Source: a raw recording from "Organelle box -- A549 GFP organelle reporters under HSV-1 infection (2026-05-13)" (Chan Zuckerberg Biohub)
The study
A549 human lung adenocarcinoma cells, each well carrying one GFP-tagged organelle marker, are filmed live with or without mCherry-tagged herpes simplex virus 1 (HSV-1) at MOI 3, on a spinning-disk confocal.

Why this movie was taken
It is one of 16 infected fields with the EEA1 marker, alongside 9 uninfected fields in well D4; the collection allows organelles to be compared with and without virus. It was not chosen for what it shows. Top left: GFP-EEA1 (early endosomes), a maximum projection that may not span the cells' depth. Top right: label-free phase, one plane, reconstructed from brightfield. Bottom left: viral mCherry, which fills infected cells, one plane. Bottom right: Hoechst (DNA), one plane. Eight frames, at 0, 3, 6, 9, 12, 15, 18 and 21 h after virus was added; 0.352 µm per pixel. Fluorescence is reduced in size and shown with gamma 0.7 and fixed contrast, so the brightest parts can saturate. Bleaching, drift and focus are not corrected. Cells can move, divide or detach unseen between frames, and fields of one well may overlap.

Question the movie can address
Do the EEA1 signal, cell shape, nuclei and viral mCherry change over 21 h after virus is added, and if so how and when?

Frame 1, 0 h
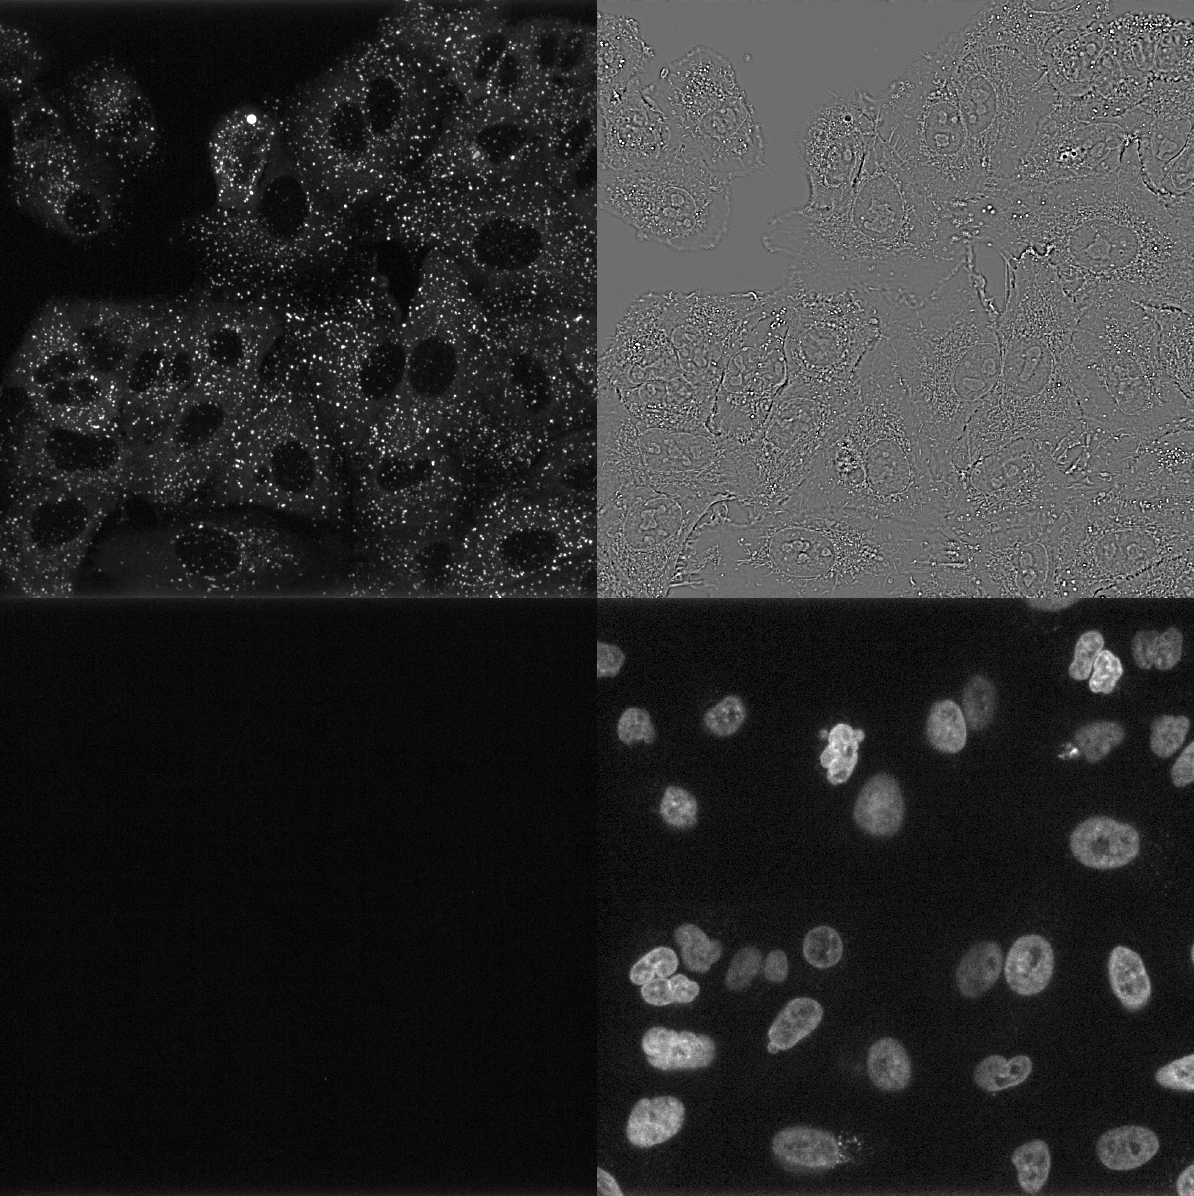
These A549 cells are flat lung epithelial cells whose early endosomes receive newly internalised membrane and cargo, then sort it for recycling or degradation. EEA1 is a Rab5 effector that binds the lipid PI3P on these endosomes and helps tether them for fusion, so its puncta report early-endosome identity, while its diffuse signal is probably the cytosolic pool. HSV-1 is known from other work to enter by fusion at the cell surface or after endocytosis, depending on cell type, and to send its genome into the nucleus for transcription and replication. The experiment asks whether that takeover alters endosomes, nuclei and cell shape; viral mCherry will report when infected cells make the tagged product.

At 0 h no cell shows detectable mCherry, as expected before viral expression, though this does not tell us whether virions have bound or entered. Most cells are well spread and joined in sheets beside cell-free ground, with many separate EEA1 puncta throughout the cytoplasm and dark nuclear areas. Nucleoli are distinct and Hoechst-stained chromatin fills the nuclei. Several nuclei are already lobed or clustered, and one narrow cell at the sheet edge combines a bright, knobbly nucleus with a large EEA1-bright body, so such irregularities cannot later be credited to the virus by default.

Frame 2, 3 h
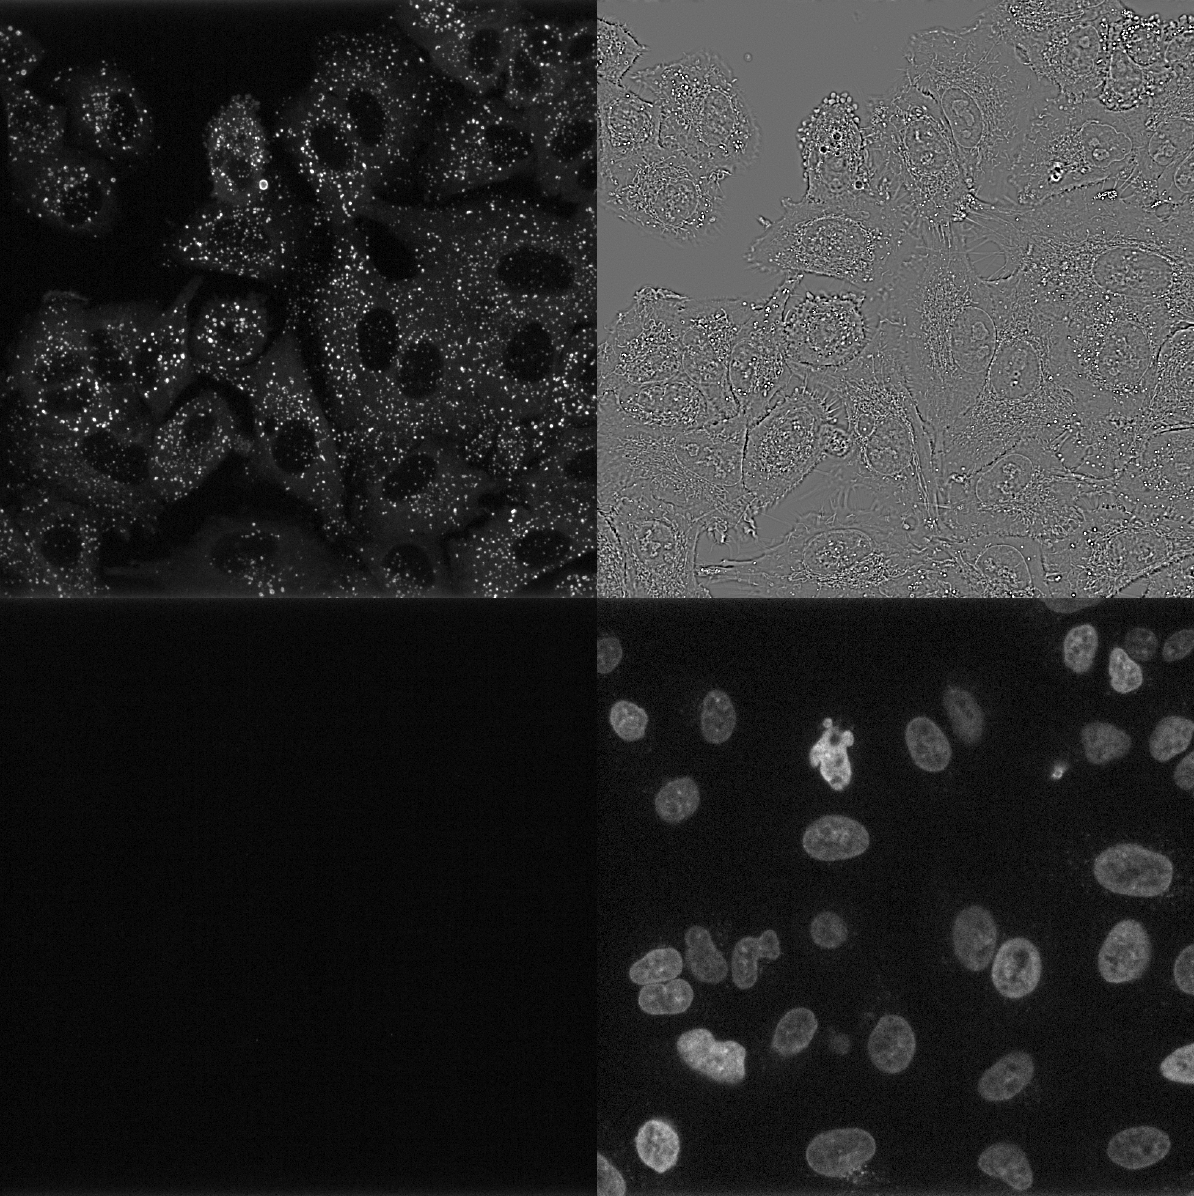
The cells are loosening and reshaping the sheet before any viral product is detectable. mCherry is still absent everywhere, which fits the lag of entry, genome delivery and early transcription but cannot show which cells are infected. Several cells on the left and centre have drawn in their margins, opening gaps between neighbours, and one has become compact and nearly round; the broad cells on the right stay spread. Early virus-induced loss of adhesion could do this. Uninfected sheets filmed identically do not draw in over the same 3 h, so ordinary migration is an unlikely cause, but a different reaction of this well to handling is not excluded.

EEA1 remains punctate. In the more compact cells the puncta look brighter and more crowded, perhaps because endosomes are packed into a smaller footprint, or because some have fused. The narrow edge cell keeps its knobbly nucleus and now looks vacuolated, with a ring-like EEA1 body at its base. Several previously lobed nuclei look smoother, and nucleoli persist. Hoechst has dimmed, but it dims in uninfected nuclei too, so at least part of this is bleaching or dye loss. None of this yet marks infection.

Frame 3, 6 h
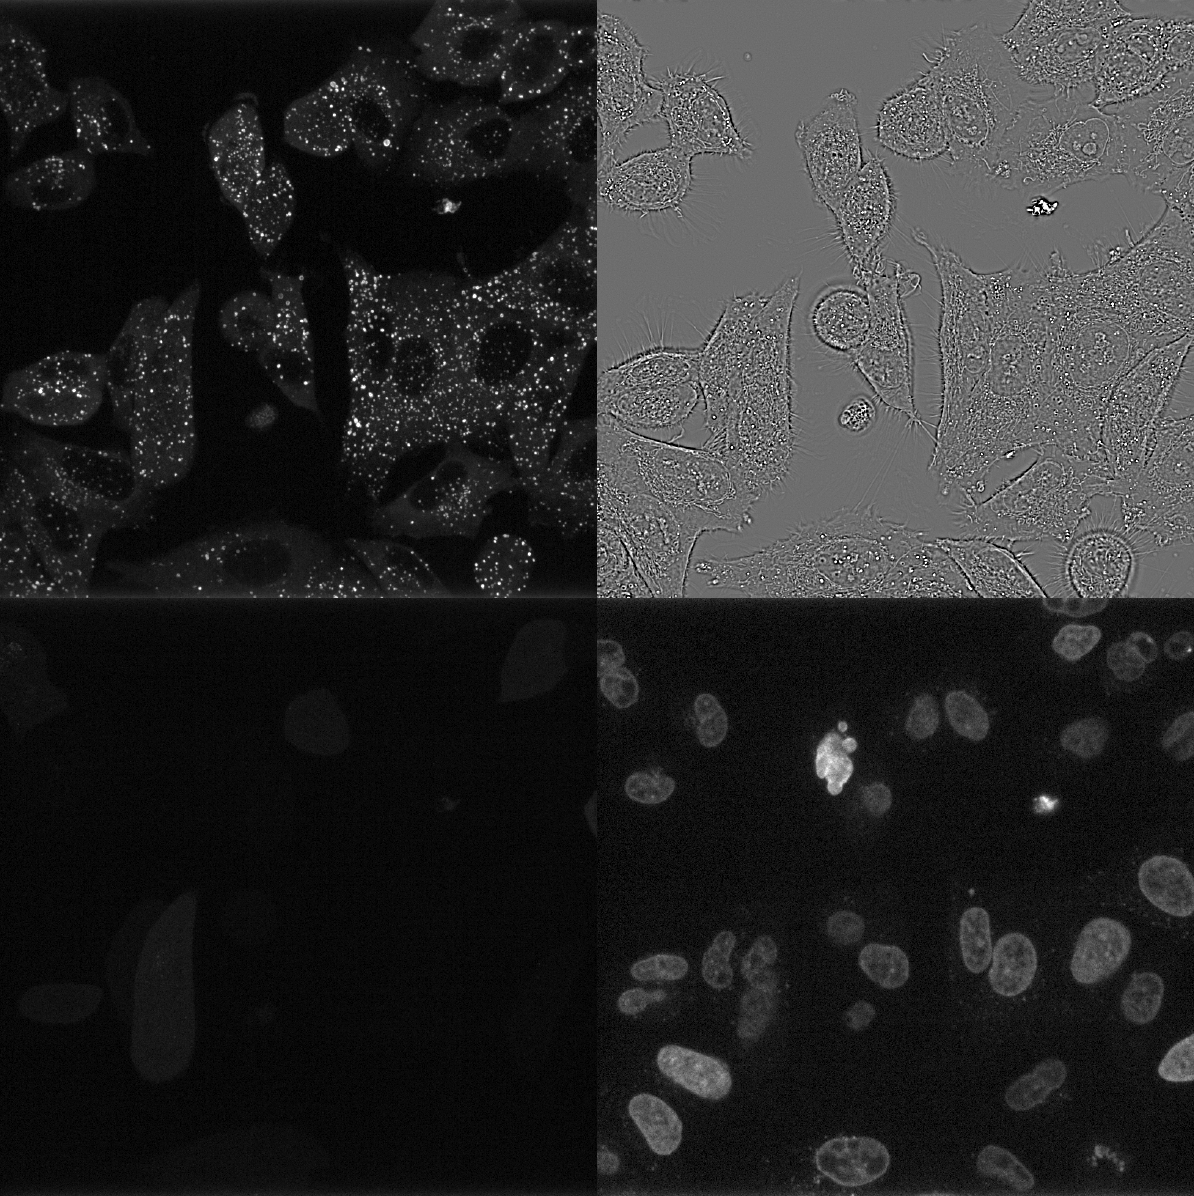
Infected cells have begun making viral product while much of the sheet pulls apart. mCherry appears for the first time, faintly and unevenly: most clearly in a tall cell at the edge of the left cluster, and weakly in several others, including the cell already round at 3 h. This staggered onset probably reflects differences in virus dose and in how fast viral genes switch on; a dark cell may still be infected.

Cells on the left and centre have retracted further, widening the gaps and leaving thin retraction fibres on the ground, while the broad right-hand sheet stays joined. Some strongly retracted cells lack detectable mCherry, so infection is not yet tied to shape cell by cell.

EEA1 endosomes are still punctate in mCherry-positive and dark cells, but they have thinned from about 80 to 58 per 1,000 square micrometres of cell since 0 h, although retraction alone should crowd them. The remaining puncta are as bright as before, and uninfected fields lose few, so bleaching is an unlikely cause; thicker cells hiding puncta from the projection could contribute.

Some mCherry-positive cells, notably at the top corners, have hollow, rim-stained nuclei, perhaps host chromatin displaced by viral replication compartments, though focus could contribute. One round, mCherry-dark cell at the lower right holds clumped chromatin, possibly mitosis.

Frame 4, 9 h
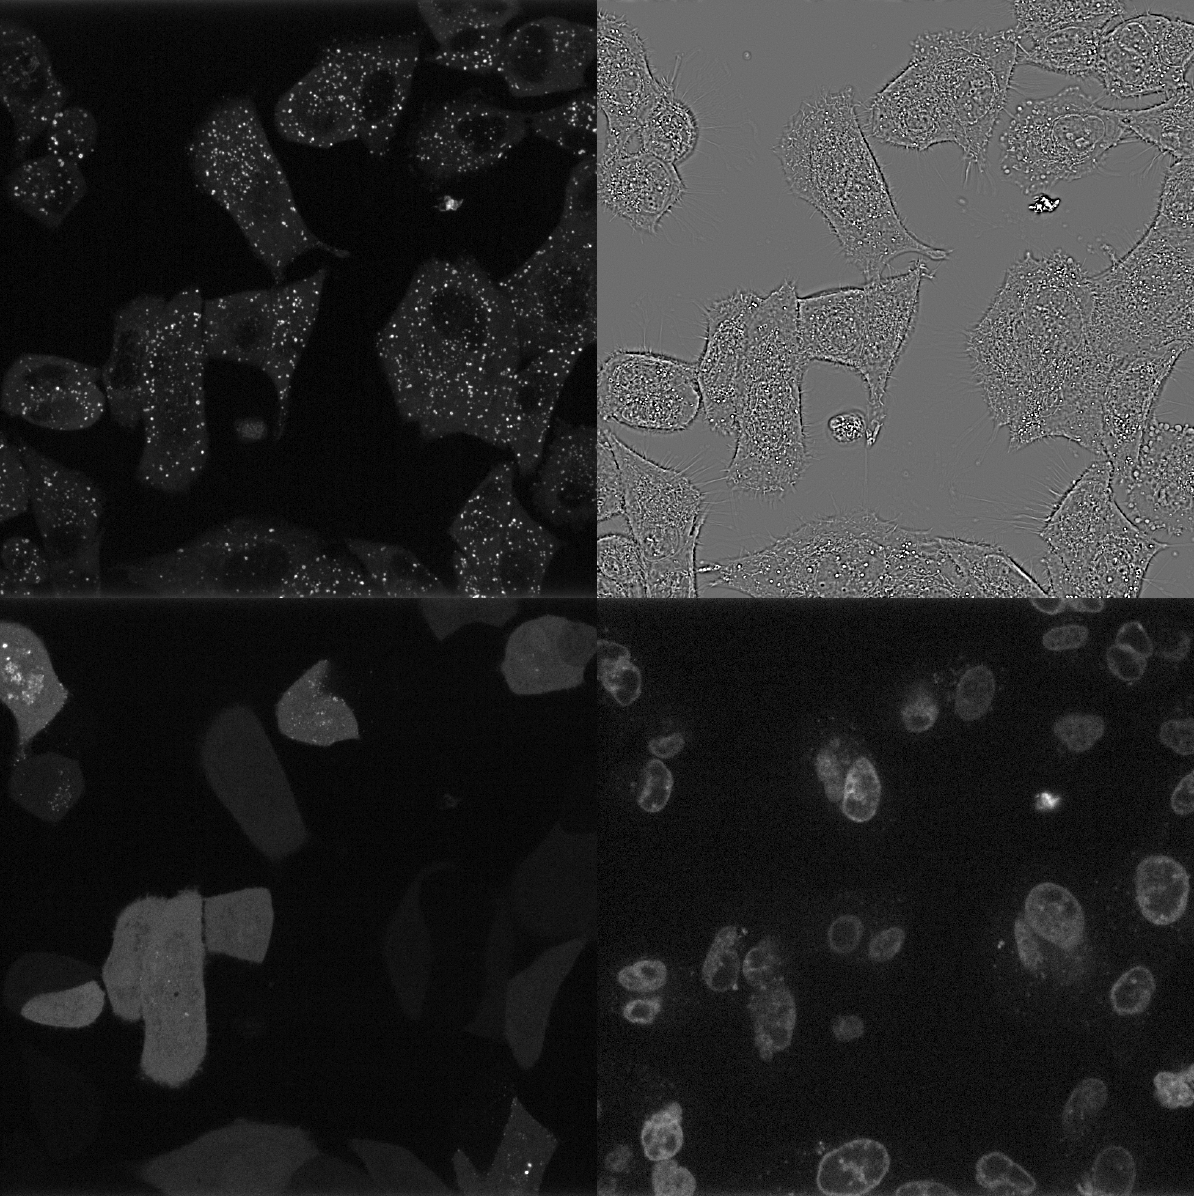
Infected cells have moved into robust viral expression. mCherry has risen sharply in the left cluster and several upper cells, is weak in parts of the right sheet, and stays dark elsewhere. Sharp brightness steps between most touching cells argue against those cells having fused. The exception is the narrow cell with the knobbly nucleus. It and its neighbour were two bodies at 6 h; now one elongated body holds two nuclei, with even mCherry from end to end and no internal boundary. The bright knobbly nucleus has become a dim, diffuse cloud beside a rim-stained one. This could be fusion, engulfment or close overlap.

In a few cells mCherry also collects in bright clusters. In the top-left cell these lie over the nuclei, so product gathered in or against the nucleus is more likely there than cell-surface virus; one plane cannot settle it.

More nuclei now look hollow, with Hoechst concentrated at the rim, strengthening the case that growing replication compartments are pushing host chromatin outward, as reported when these compartments expand in other cells [PMC6832731].

The right sheet, until now joined, is drawing in its left margin and opening gaps. Yet the round central cell appears to have flattened into an mCherry-positive cell, so rounding is not a one-way sign of infection.

EEA1 endosomes remain separate puncta even in bright cells, but they are dimmer and sparser in the top-left cell and the right sheet. Uninfected cells keep theirs, which weakens bleaching as the cause.

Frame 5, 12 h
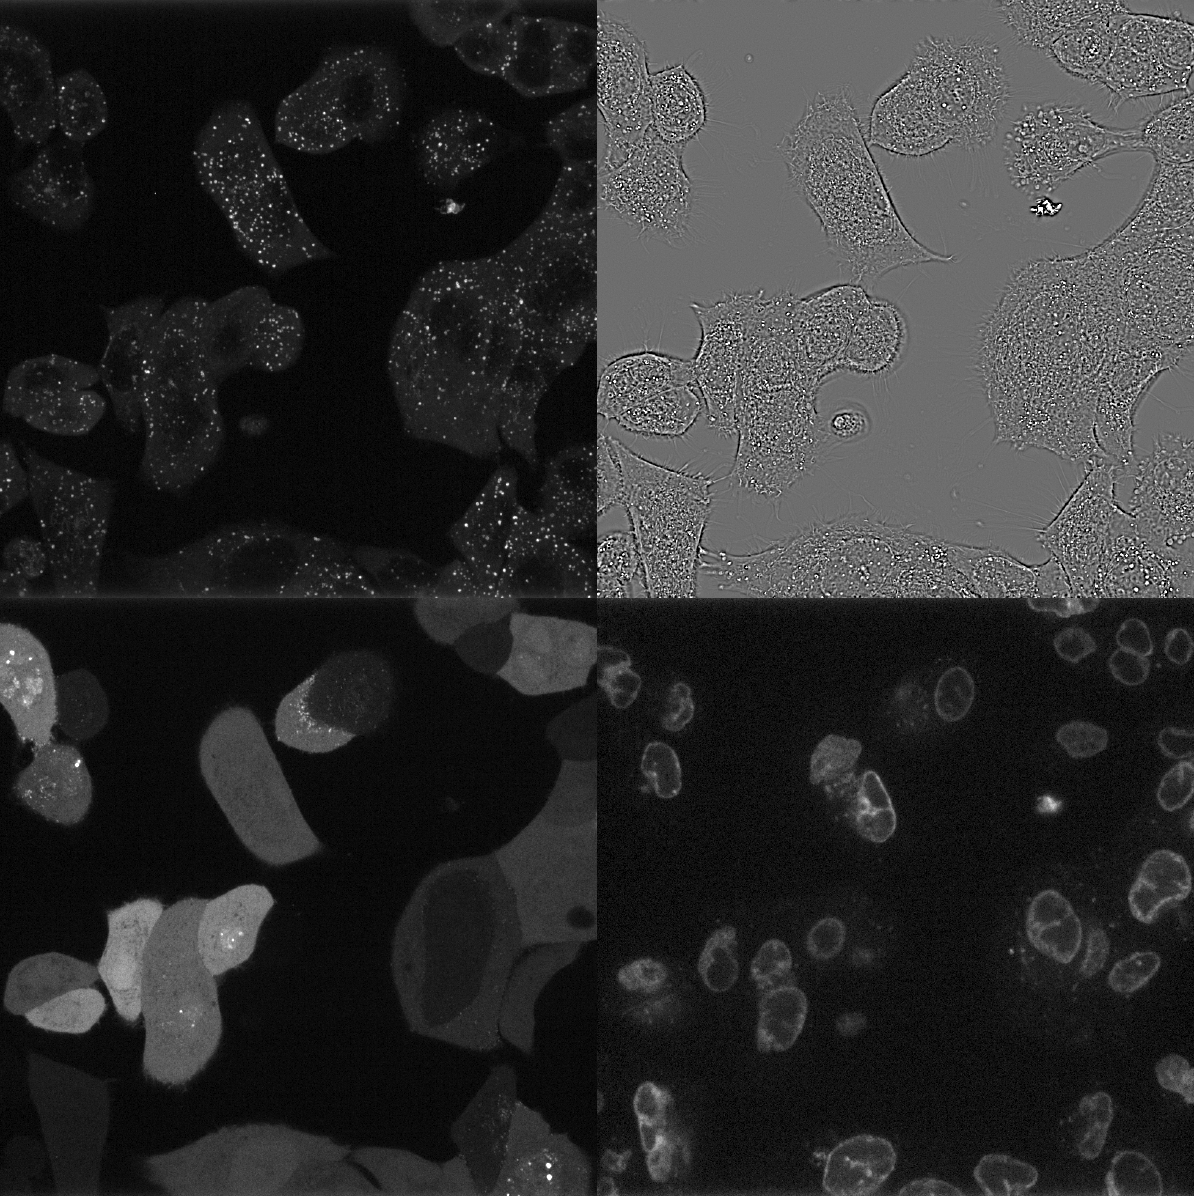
Viral expression has spread through most of the field, while the expressing cells' nuclei are being reorganised more deeply. The right sheet now carries clear mCherry, and the left cluster is brighter. Cell boundaries stay sharp: in that sheet a dim cell, its profile much larger than its nucleus, sits inside a brighter one, so they overlap or wrap around each other rather than fuse. More cells hold bright mCherry clusters. In the left cluster these lie within the Hoechst outlines, as nuclear capsid assembly or protein aggregates would; in the upper pair's brighter cell many lie outside the nucleus.

Several nuclei now show large dark chambers split by thin chromatin strands, as expected if replication compartments enlarge and merge.

EEA1 puncta have dimmed in the left cluster's mCherry-bright cells but stay bright in the elongated, moderately positive cell above. Bleaching alone should not be this uneven, and uninfected cells keep their puncta through the same exposures; altered endosomes, or depth, might explain it.

Rounding still does not track mCherry: a spindle-shaped, mCherry-dark cell beside the left cluster has rounded up with bright EEA1 puncta. The right sheet's margin has smoothed, so its 9 h gaps were not steady breakup.

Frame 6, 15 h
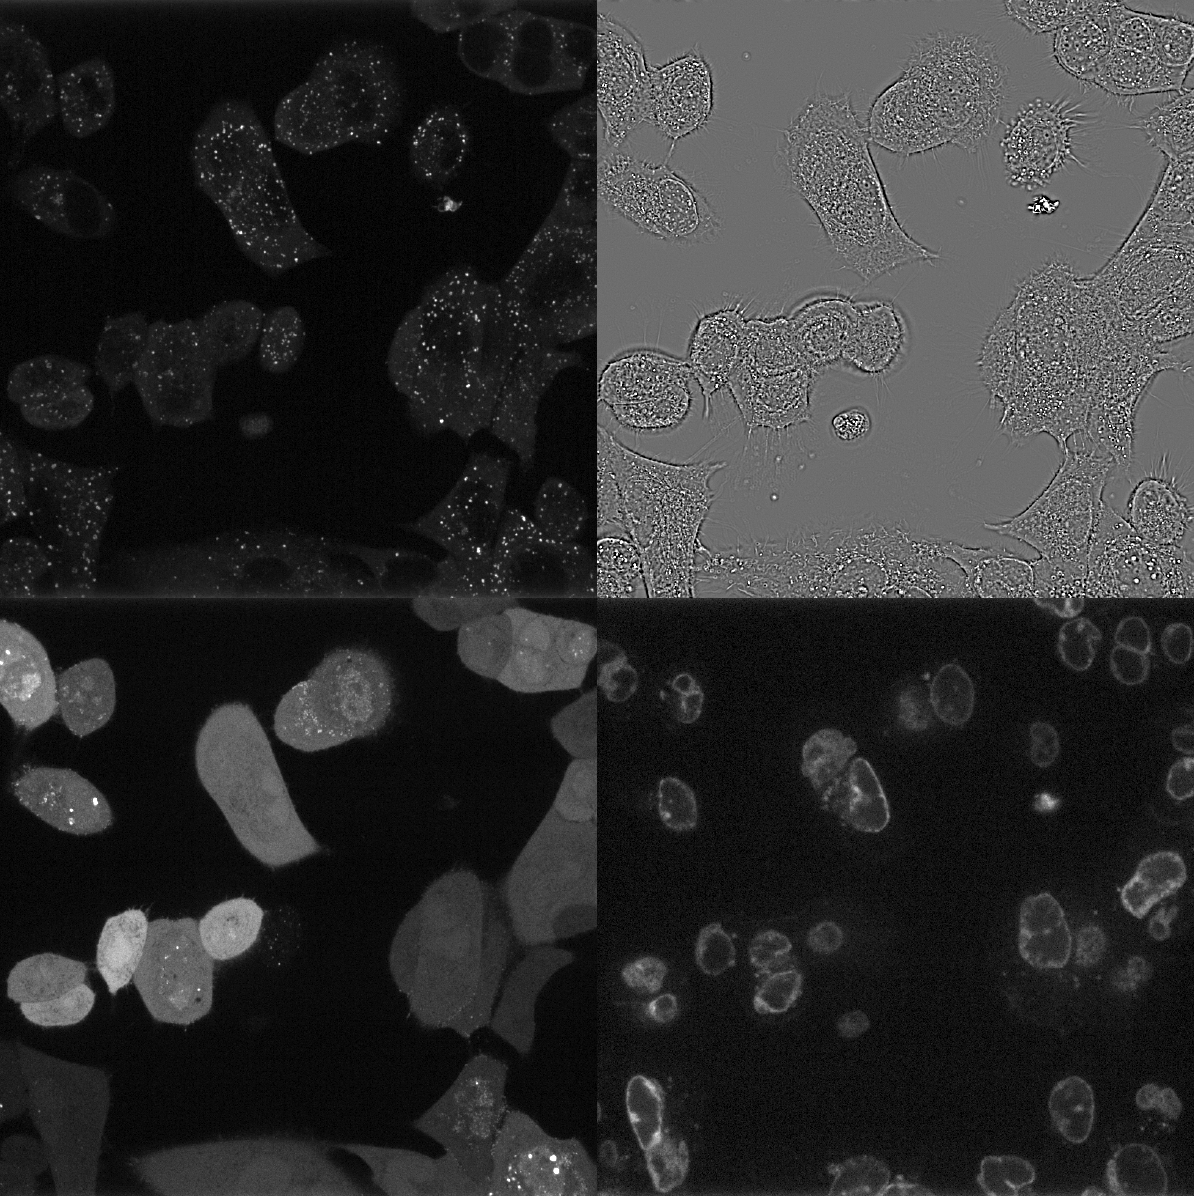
Late expressers are catching up while some strongly expressing cells contract. The dim cell within the right sheet is now slightly brighter than its surround, and dim cells at the top have also gained mCherry, so their darkness at 12 h was delay rather than resistance. The formerly dim cell of the upper pair has risen steeply, and granular mCherry is beginning to gather over its nucleus. Left-cluster cells have shortened into compact bodies with fine retraction fibres, probably from weakening adhesion and cytoskeletal remodelling. Contraction does not simply follow mCherry: the elongated cell stays spread at about the same level as the cluster's central cell, the brighter top-left cell stays spread too, and a mCherry-dark cell at the upper right has rounded up.

EEA1 puncta are now faint in the contracted, mCherry-bright cells. Compaction should crowd and brighten them, so this favours reduced EEA1 on endosomes, perhaps through lost PI3P or viral shutoff of host synthesis. The elongated cell keeps as many puncta as at 12 h, but they are about 30% dimmer, so its endosomes are starting to change before their number falls. Much of the right sheet keeps bright puncta.

Left-cluster nuclei remain rim-stained as their cells contract. The rounded, otherwise dark neighbour now carries faint mCherry specks, possibly adhering or internalised virus, or early product.

